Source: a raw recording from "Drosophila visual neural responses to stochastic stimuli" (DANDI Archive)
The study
The authors altered ion channel expression in single cell types of the fly's motion-detection circuit and imaged neurons while flies viewed visual stimuli, to ask how the timing of excitatory and inhibitory inputs relates to the speed tuning of the direction-selective cells T4 and T5. T4 receives excitation from Mi1 and Tm3.

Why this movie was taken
It is one of many recordings comparing manipulated flies with genetic controls. This living female Drosophila melanogaster has RNAi against the calcium channel cacophony in Mi1; the imaged cells are Tm3 neurons in the optic lobe, carrying GCaMP6f (brighter when calcium rises). Single two-photon fluorescence panel, 930 nm excitation. The clip is an excerpt (raw frames 8327-9106 of 11577); 4 raw frames are averaged per movie frame, about 0.31 s each, 0-59.69 s from the clip's start, assuming 13 Hz (a series header says 3 Hz, taken to be an error). Averaging hides faster changes. The frames appear already motion-corrected, so jumps or black margins may be artefacts; smoothing is 1 px and contrast is fixed. Scale, orientation and the stimulus shown are not recorded; horizontal stripes or uniform flicker are probably stray stimulus light. No label names the structures. The clip was not chosen for its content and may be uneventful.

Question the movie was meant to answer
Does fluorescence in the Tm3 neurons change during the clip, and if so where, when and how fast?

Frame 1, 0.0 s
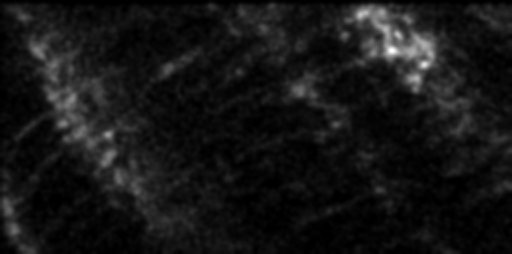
Tm3 neurons are columnar cells of the fly's optic lobe that carry brightness-increase (ON) signals from the medulla toward motion-detecting circuits. From other work, each receives input from the lamina neuron L1, whose glutamate is inhibitory here, so light releases Tm3 from inhibition; GABA also helps to shape the ON response (PMC6845231). Tm3 depolarises, calcium enters, and its terminals release acetylcholine onto T4 dendrites in medulla layer M10, alongside Mi1; its axon continues to the lobula. In this fly, RNAi against cacophony should weaken calcium-driven release from Mi1, not directly from Tm3. Recording Tm3 therefore asks whether the parallel excitatory pathway keeps its activity, or shifts through circuit feedback, when Mi1 output is impaired.

At the start, GCaMP6f outlines an oblique band of beaded, repeating puncta, probably the column-by-column arbors of many Tm3 cells in one neuropil layer. Thin, roughly parallel processes, likely axons, cross the darker region beyond it, and a second, sparser inner row of patches faces a third row with a much brighter varicose cluster. I will call this third row terminals for short, but Tm3 has dendrites in M1 and M5 and output in M9/10 (PMC6845231), and nothing here shows which layer it is. Its brightness may mean high calcium, but it could equally reflect stronger indicator expression or better focus; one frame cannot separate these. Any response must appear as a change from this baseline.

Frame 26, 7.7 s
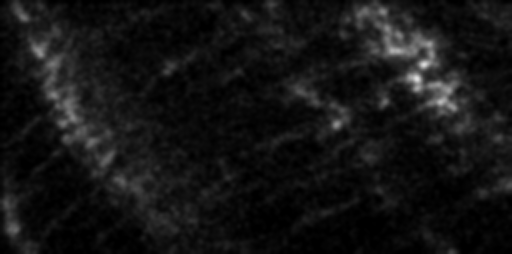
Tm3 calcium probably pulses in one group of columns, then rises and stays raised in their neighbours. The initially bright cluster fades by 2.8 s, jumps within one step to a peak above its starting level at 3.4 s together with its facing inner-row patch, and subsides by 4.0 s. The adjoining lower arbor, faint at the start, joins that pulse weakly, then nearly doubles between 4.0 and 4.6 s and stays above its early level to 7.7 s, with another peak near 7.4 s. A lower inner-row patch climbs with it while the upper one dims. Such paired changes would fit single Tm3 cells carrying calcium into arbors in two layers, as columns see different local light, although I cannot trace the cells between rows.

Focus change is a serious alternative. Different axons become visible over the same period, and the beaded band across the field loses some inner puncta. The 3.4 s pulse, with the cluster's shape kept, and the lower arbor's fast step look more like calcium, but brief brain movement could mimic both. Neither change isolates an effect of the Mi1 knockdown.

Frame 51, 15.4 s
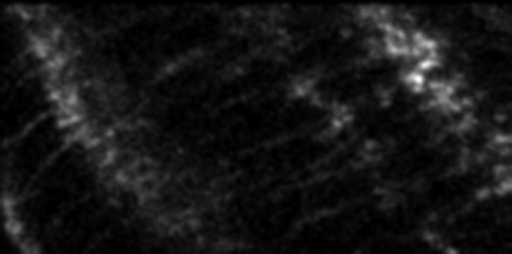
Calcium in the Tm3 arbors probably rises and falls in neighbouring groups of columns, so the brightest spot moves along the row of varicose terminals. The lower arbor, raised since about 4.5 s, loses most of its signal by 8.9 s, over about a second, as GCaMP6f can when calcium entry stops. Its upper neighbour first peaks at 9.8 s, together with a thin process that appears to enter it and the facing inner-row patch, which suggests that one cell's neurite and arbor are active together. A higher peak at 11.1 s brings in the varicosities between them, and the row then dims to a low at 13.2 s. The lower arbor returns within one step at 14.2 s, about 10 s after its first rise, and arbors farther along brighten by 14.8 s. Local light reaching these columns in turn could produce this order.

The same puncta returning in place weakens my earlier idea of a lasting focus change. Reversible brain movement remains possible: the outer beaded band also dims from 9.5 to 11.4 s and peaks again at 14.2 s, with different axons becoming visible. A stimulus-locked response cannot be established.

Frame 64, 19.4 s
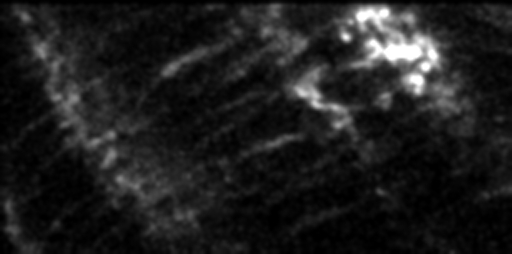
Calcium probably surges through a group of neighbouring Tm3 columns at the end of this interval. Between 18.8 and 19.4 s the upper varicose terminals jump from their dimmest to their brightest of the interval, about 2.7-fold, in the same puncta. The facing inner-row arbors, a process running into the terminals and several axons brighten with them, while the lower arbor hardly changes. Activity spanning two layers and the fibres between fits whole cells depolarising together, and opening of their voltage-gated calcium channels would explain so fast a rise.

Before this, the lower columns stay active in repeated pulses: the lower arbor peaks near 16.0 and 18.2 s, usually with the central varicosities, and the farthest arbors are bright until about 17.5 s, then fade. These groups overlap in time, so repeated local ON input fits better than one edge crossing the row, but the stimulus is unknown.

The outer beaded band gains only about a third, which argues against a uniform light artefact. Some movement is still likely, because axons beyond that band fade. Whether Mi1 knockdown alters this response cannot be judged without controls.

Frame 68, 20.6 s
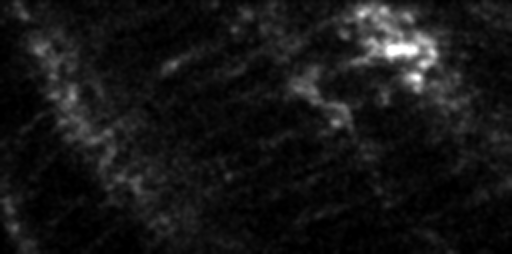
The calcium surge in this group of Tm3 columns begins to decay here. The terminals and facing inner-row arbors stay bright until about 20.0 s, then fall together through 20.3 and 20.6 s, along with the process running into the terminals. By 20.6 s the inner row and central varicosities have lost about two-thirds of their gain, but the upper terminals only about half, so the cells are not yet back at rest. A decline at this speed suits GCaMP6f releasing calcium as the cells repolarise, their calcium channels close, and pumps and buffers clear the ion. Probably the ON drive ended and L1's inhibitory glutamate returned, or Tm3 adapted; from other work, its ON responses are fairly transient (PMC6845231).

Both layers dimming together supports whole-cell activity, and the outer beaded band, which keeps most of its signal, argues against a global light change. However, axons flicker and the band's puncta rearrange by 20.6 s, so a small focus shift may deepen the fall.

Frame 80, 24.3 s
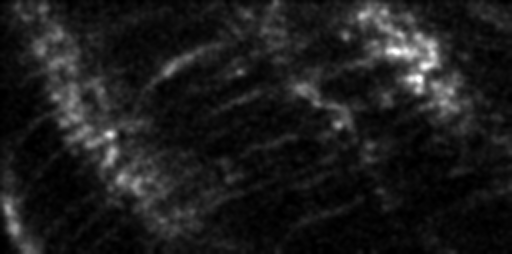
Tm3 calcium probably reaches a low point and then rises again in two pulses, now across more of the population. The terminals keep dimming until 21.8 s, when one lower varicosity almost vanishes. They start to rebound within one step and peak at 22.8 s, sag to a second low at 23.4 s and climb again by 24.3 s. The outer beaded band, the inner-row arbors and many axons join both rises, the band most strongly in the second, which could mean that many columns received an ON signal together and depolarised along their length.

The rise is not uniform: the lower arbor along the terminal row gains clearly, while the upper varicosity that dominated at 20.6 s stays below its earlier level. A simple light or gain change would not reverse that ranking, so column-specific calcium probably contributes.

However, long stretches of axon sharpen at 22.2–22.5 and 24.3 s and blur between, as they would if the brain moved through the focal plane. This field-wide covariation means that movement may share in both pulses.

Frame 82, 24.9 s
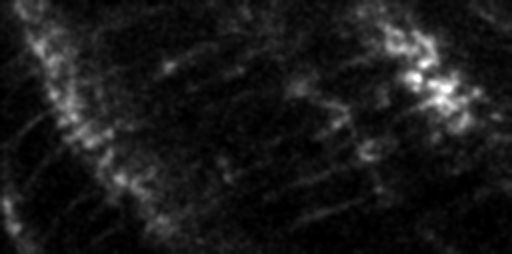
The Tm3 signal moves to the lower columns again, probably because calcium rises there on a repeating schedule. The lower arbor of the terminal row gains most of its brightness within one 0.3 s step and is brighter still at 24.9 s, with the thin process entering it now distinct. The upper arbor dims while the varicosities between them stay bright. In the inner row, the upper patch fades as the lower one brightens.

GCaMP6f can rise this fast when a Tm3 cell depolarises and its calcium channels open, and local light reaching these columns could explain the matched shift in both layers. The same arbor switched on near 4.5 and 14.2 s, so the onsets are about 10 s apart, as a repeating stimulus would produce.

Brain movement is not excluded: the beaded band loses its inner puncta, a long axon breaks up, and fibres beyond the band sharpen, as in a small tilt. But sideways displacement of the tissue stays smaller than a punctum and does not follow the arbor's brightness, so movement alone explains the switch poorly; a shift in depth would escape that test.

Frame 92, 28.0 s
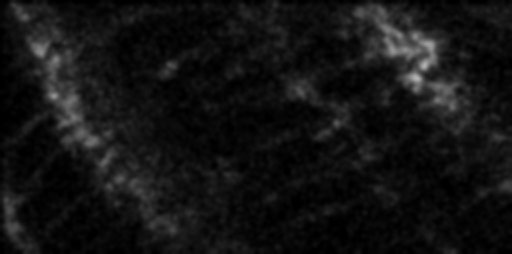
Calcium probably drains from the Tm3 arbors that had just brightened, then a brief second rise favours their neighbours. The lower terminal arbor loses most of its signal by 25.5 s and keeps fading until 26.5 s, while its partner patch in the inner row also fades. A fast fall with a slower tail fits calcium channels closing, followed by clearance and GCaMP6f unbinding. The upper arbor declines much less.

By 27.1 s the intermediate varicosities have rebounded strongly, and with the upper arbor and upper inner-row patches they stay bright at 27.4 s. The lower arbor recovers only partly. This unequal rise suggests column-specific depolarisation across two layers, probably from local ON input, and a uniform gain change would not explain it.

The return to dimness at 28.0 s is less specific: axons and inner-row patches also fade, and the beaded band weakens slightly, so movement out of focus may contribute. Tilting remains possible throughout.

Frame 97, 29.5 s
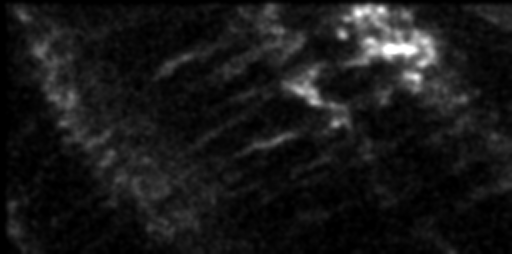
Calcium probably surges again through one group of Tm3 columns, after a quiet phase. The terminals and inner-row arbors sink to a low at 28.6–28.9 s, when the farthest arbors along the row flash briefly, begin to recover at 29.2 s, and make most of the rise by 29.5 s. The upper terminals, the process entering them, the facing inner-row arbors and several axons brighten together, while the lower terminal arbor stays dim. Such a pattern fits a local ON input depolarising whole cells and opening their calcium channels, with neighbouring columns left out.

The surge resembles the one at 19.4 s in much the same arbors, and a weaker one near 9.8 s used the same process and inner-row patch. Three events about 10 s apart, always just after the lower arbor's active spell, suggest a rhythm. A repeating stimulus could explain it, but periodic movement would also fit.

Movement clearly contributes: the inner-row arbors change shape from 29.2 s, the registration margin has widened just before, and the outer beaded band becomes more diffuse with little brightening. Refocusing may therefore inflate the rise, though the strong local gain makes added calcium plausible.

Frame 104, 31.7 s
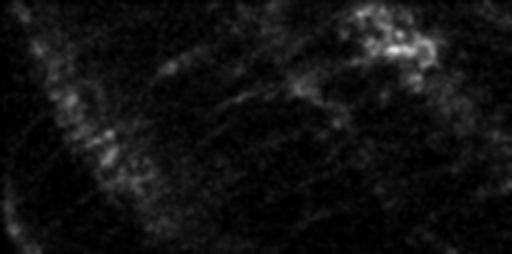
The Tm3 columns that surged at 29.5 s reach their calcium peak at 29.8 s, stay high until about 30.5 s, then probably repolarise and clear it. The inner-row patch falls slightly ahead: at 30.8 s it keeps about two-fifths of its gain and the upper terminals about three-fifths, judged where they are not clipped. Both then drop sharply by 31.1 s and decline more slowly to 31.7 s. Calcium channels closing, followed by extrusion and GCaMP6f unbinding, would give this fast fall and slower tail.

The central varicosities dip at 30.2 s and recover fully at 30.5 s, as a brief second depolarisation of those cells would produce. That pulse, rather than slower clearance, probably explains why they are still bright at 30.8 s. The small lead of the inner row could reflect different calcium handling or cells ending their responses at different times.

The terminals keep largely the same shape as they dim, which favours calcium over focus loss. However, one axon disappears, another emerges by 31.7 s, and the outer beaded band's puncta sharpen and brighten slightly then, so some refocusing, or activity in other columns, accompanies the late phase.

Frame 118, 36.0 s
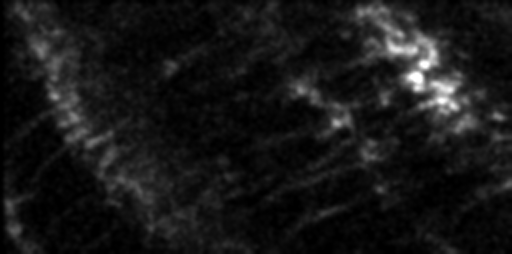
Calcium probably rises in two pulses after a quiet phase, and the second favours the columns left out of the 29.5 s surge. The terminals stay weak to 33.8 s, brighten by 34.5 s, sink by 35.4 s and exceed their first peak at 36.0 s. The small varicosity and lower arbor gain most, along with the process entering that arbor and the lower inner-row patches. Arbors keeping their outlines while dimming between pulses suits Tm3 cells repolarising and then reopening calcium channels, perhaps as local ON input returns.

The first pulse also includes the outer beaded band and many axons, so a shared ON signal, refocusing or a gain change could explain it. The second is more selective: the band does not brighten again. The upper arbor rises with the lower one, unlike at 24.9 s, so simple tilting between them explains this less well. Still, sharper lower axons suggest some refocusing.

The lower arbor's step at 34.5 s is its fourth onset about 10 s apart, after those near 4.5, 14.2 and 24.5 s. Other Tm3 recordings from this study, in control and knockdown flies, also repeat at about 10 s, so a shared stimulus cycle is now the likeliest cause.

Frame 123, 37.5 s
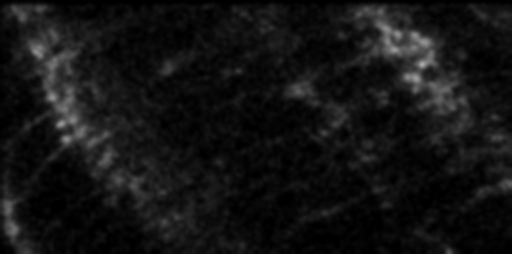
The Tm3 columns that peaked at 36.0 s probably repolarise and clear part of their calcium in stages. The lower terminal arbor and the process entering it drop within one step by 36.3 s. The row then holds a plateau with a slight recovery at 36.6–36.9 s, before falling again through 37.2 and 37.5 s. Such a plateau could mean that weaker ON drive keeps some calcium channels open before they close, leaving pumps and buffers to clear the ion. The two central varicosities stay brightest longest, though clipping hides how far they had fallen at first. The lower inner-row patches fade with the terminals, as expected if whole cells are repolarising. The lower arbor at 37.5 s is still above its quiet level near 33 s, so this spell of activity is weakened, not over.

The terminals keep their outlines to 37.2 s, which favours calcium for the early decline. The last drop is less secure: the outer beaded band and axons dim with the terminals at 37.5 s, the band's puncta and the fibres beyond it look sharper, and a registration margin appears, so movement may deepen the fall.

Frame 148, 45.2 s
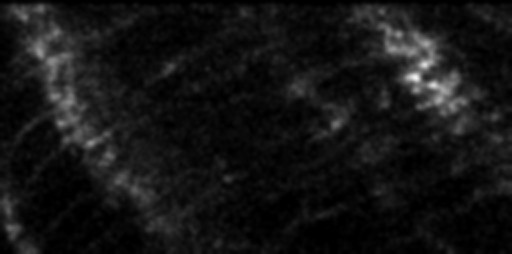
Calcium probably passes from the lower and central Tm3 terminals to the upper arbor, subsides, then returns abruptly to the lower group. At 38.8 s the central varicosities, lower arbor and lower inner-row patches are bright together. By 40.0 s the lower group has nearly gone dark, while the upper arbor, the process entering it and the upper inner-row patch stand out. An ON edge crossing columns could depolarise neighbouring Tm3 cells in this order, or the groups could answer different parts of a stimulus cycle.

The upper arbor then dims by 41.2 s and sinks to a low at 43.1 s. A short pulse at 43.4–43.7 s lifts the upper and central terminals with the inner row, and is gone by 44.0–44.3 s. At 44.6 s the lower arbor more than doubles within one step, with the central varicosities, the lower inner-row patch and the outer beaded band, and remains bright to 45.2 s. So fast a rise across layers fits calcium channels opening in whole cells.

The upper arbor's peak comes about 10 s after the one at 29.8 s, and the lower arbor's step about 10 s after the one at 34.5 s, which strengthens the case for a roughly 10 s rhythm. However, axons and band puncta also change between these states, so brain tilt at the same rhythm may contribute.

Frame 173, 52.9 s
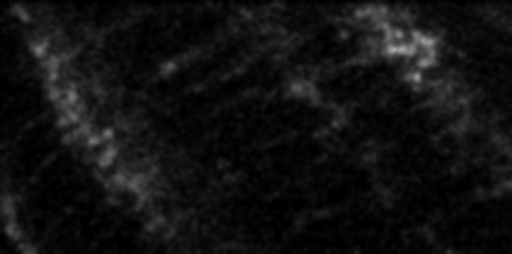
Tm3 calcium probably empties to a low, surges in the central and lower columns, then passes to the upper arbor. The whole terminal row sinks to a first low at 46.2 s, recovers briefly at 46.5 s and is weakest at 47.4–48.0 s, as if the cells had repolarised and cleared calcium. It then climbs over about a second, and by 49.2 s the central varicosities are at their brightest of the interval, with the lower arbor and lower inner-row patch raised too, which suits whole cells depolarising. By 49.8 s the lower arbor is dark, and at 50.5–50.8 s the upper arbor and the process entering it stand out. The upper arbor then declines to 52.9 s, with a brief partial return of the central varicosities at 51.4 s.

The same lower-to-upper order appeared at 38.8–40.0 s, so the roughly 10 s rhythm gains support, as a repeating stimulus would produce. The outer beaded band does not share the surge, but axons and band puncta shift again at 50.5 s, so rhythmic brain tilt could still contribute to this sequence.

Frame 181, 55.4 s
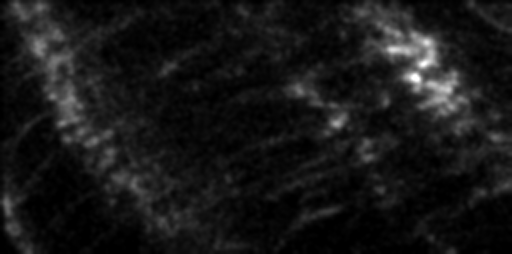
Tm3 calcium probably rises in two pulses, first in the upper and central columns, then across the lower ones too. The terminals reach a low at 53.2 s, partly recover by 53.8 s and jump at 54.5 s within one step. The upper arbor, central varicosities and facing inner-row arbors brighten together, while the outer beaded band barely gains, as local depolarisation opening calcium channels would predict. The first group dims by 55.1 s, then rebounds at 55.4 s as the lower arbor and lower inner-row patches light up strongly.

A similar broad-then-lower sequence appeared at 24.3–24.9 s and 34.5–36.0 s, which strengthens the roughly 10 s rhythm. Because the order here is upper to lower, the lower-to-upper passage I stressed earlier is probably only part of a longer cycle, not a single edge crossing.

From 55.1 s, however, lower axons sharpen and fibres beyond the band emerge, so refocusing probably inflates the lower arbor's gain. The 54.5 s jump, which keeps the arbors' outlines, is better evidence for calcium.

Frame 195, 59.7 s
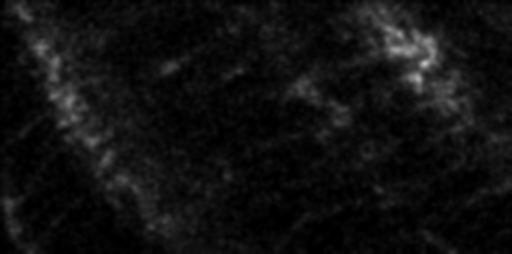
Calcium in the Tm3 terminals probably drains, then builds through one more surge and falls within a second. By 56.0 s the whole terminal row, the inner-row patches and many axons have dimmed; the terminals' outlines change and the outer beaded band weakens too, so movement probably contributes to this fall. A partial rebound at 56.3–56.6 s is lost again by 56.9 s.

The next rise comes in steps, at 57.2 s, at 57.8–58.2 s and most sharply between 58.5 and 58.8 s, as if ON drive repeatedly pushed calcium entry ahead of clearance. The upper arbor, central varicosities, lower arbor, inner-row arbors and the process entering the terminals all peak together at 58.8 s, the lower arbor having gained more than two-fold, so many columns depolarising together is plausible. All then fall in step, by about two-fifths at 59.1 s and nearly to the 56.9 s level by 59.7 s. The terminals' outlines are kept and the outer band changes little, which favours repolarisation and calcium clearance over defocus.

The lower arbor has switched on near 4.5, 14.2, 24.5, 34.5, 44.6 and 55.2 s, so a rhythm of about 10 s is now well supported. A repeating stimulus is its likeliest cause, although movement at the same rhythm cannot be excluded and any effect of Mi1 knockdown remains undetermined.

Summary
Tm3 neurons relay brightness increases through columns of the optic lobe. From other work, light lifts L1's glutamatergic inhibition, Tm3 depolarises, calcium enters, and its terminals excite T4 in parallel with Mi1. Here GCaMP6f shows an outer beaded band of arbors, crossing axons, a sparse inner row and a bright varicose row, called terminals for convenience; the layers are unidentified.

Activity alternated between neighbouring groups of columns on a cycle of about 10 s. The lower arbor switched on near 4.5, 14.2, 24.5, 34.5, 44.6 and 55.2 s and stayed raised, with fluctuations, for about four to five seconds. As each spell from the first to the fifth ended, the upper columns took over (about 9.8, 19.4, 29.8, 40.0 and 50.5 s), with the process entering them and the facing inner-row patch, as if whole cells had depolarised; the surges at 19.4 and 29.8 s were strongest. At the end, all terminal groups peaked together at 58.8 s. The outer band changed less, tending to rise at the lower group's onset. Calcium probably drives most of this cycle, since a repeating stimulus fits its timing, but focus changes accompany it.

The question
Yes, fluorescence clearly changes, most strongly in the terminal row and the facing inner-row arbors. The fastest rises take one or two frames (0.3–0.6 s): 3.1–3.4, 18.8–19.4, 29.2–29.5, 44.3–44.6 and 54.2–54.5 s. Falls take roughly 0.3–1 s (20.0–20.6, 30.8–31.1, 39.1–39.4, 58.8–59.7 s), some with slower tails; averaging and display clipping limit these estimates.

Outlines kept through the 54.5 s jump and the final fall favour calcium, and sideways movement was smaller than a punctum and did not follow the lower arbor's brightness. Changed axons and band puncta still point to some movement in depth. The stimulus record is missing, so locking to it cannot be shown, and the effect of Mi1 knockdown cannot be judged.

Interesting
1. The 10 s cycle is also the strongest rhythm in five other Tm3 recordings from this study, three of them controls and two from other knockdown flies. A stimulus shown for about five seconds in every ten is therefore the likeliest cause, and the rhythm does not need Mi1 knockdown. Brain movement evoked by the same stimulus could add to it. Aligning traces to the stimulus log and recording a calcium-insensitive red marker in the same cells would separate these.

2. Neighbouring columns answer at different points of the cycle: the lower group during one half, the upper group as that half ends. They may view different parts of the display, some lit when the stimulus appears and others when it goes, or tilt may favour each in turn. The alternation is clear, its reason uncertain. One control fly also shows differently timed regions. Mapping receptive fields would test it.

3. A small group of columns dominates while the outer band barely joins its surges. Local receptive-field stimulation, weaker calcium entry in that layer or uneven expression could explain this. The contrast is clear, the reason uncertain. Normalising to the red marker, in knockdown and control flies, would test it.

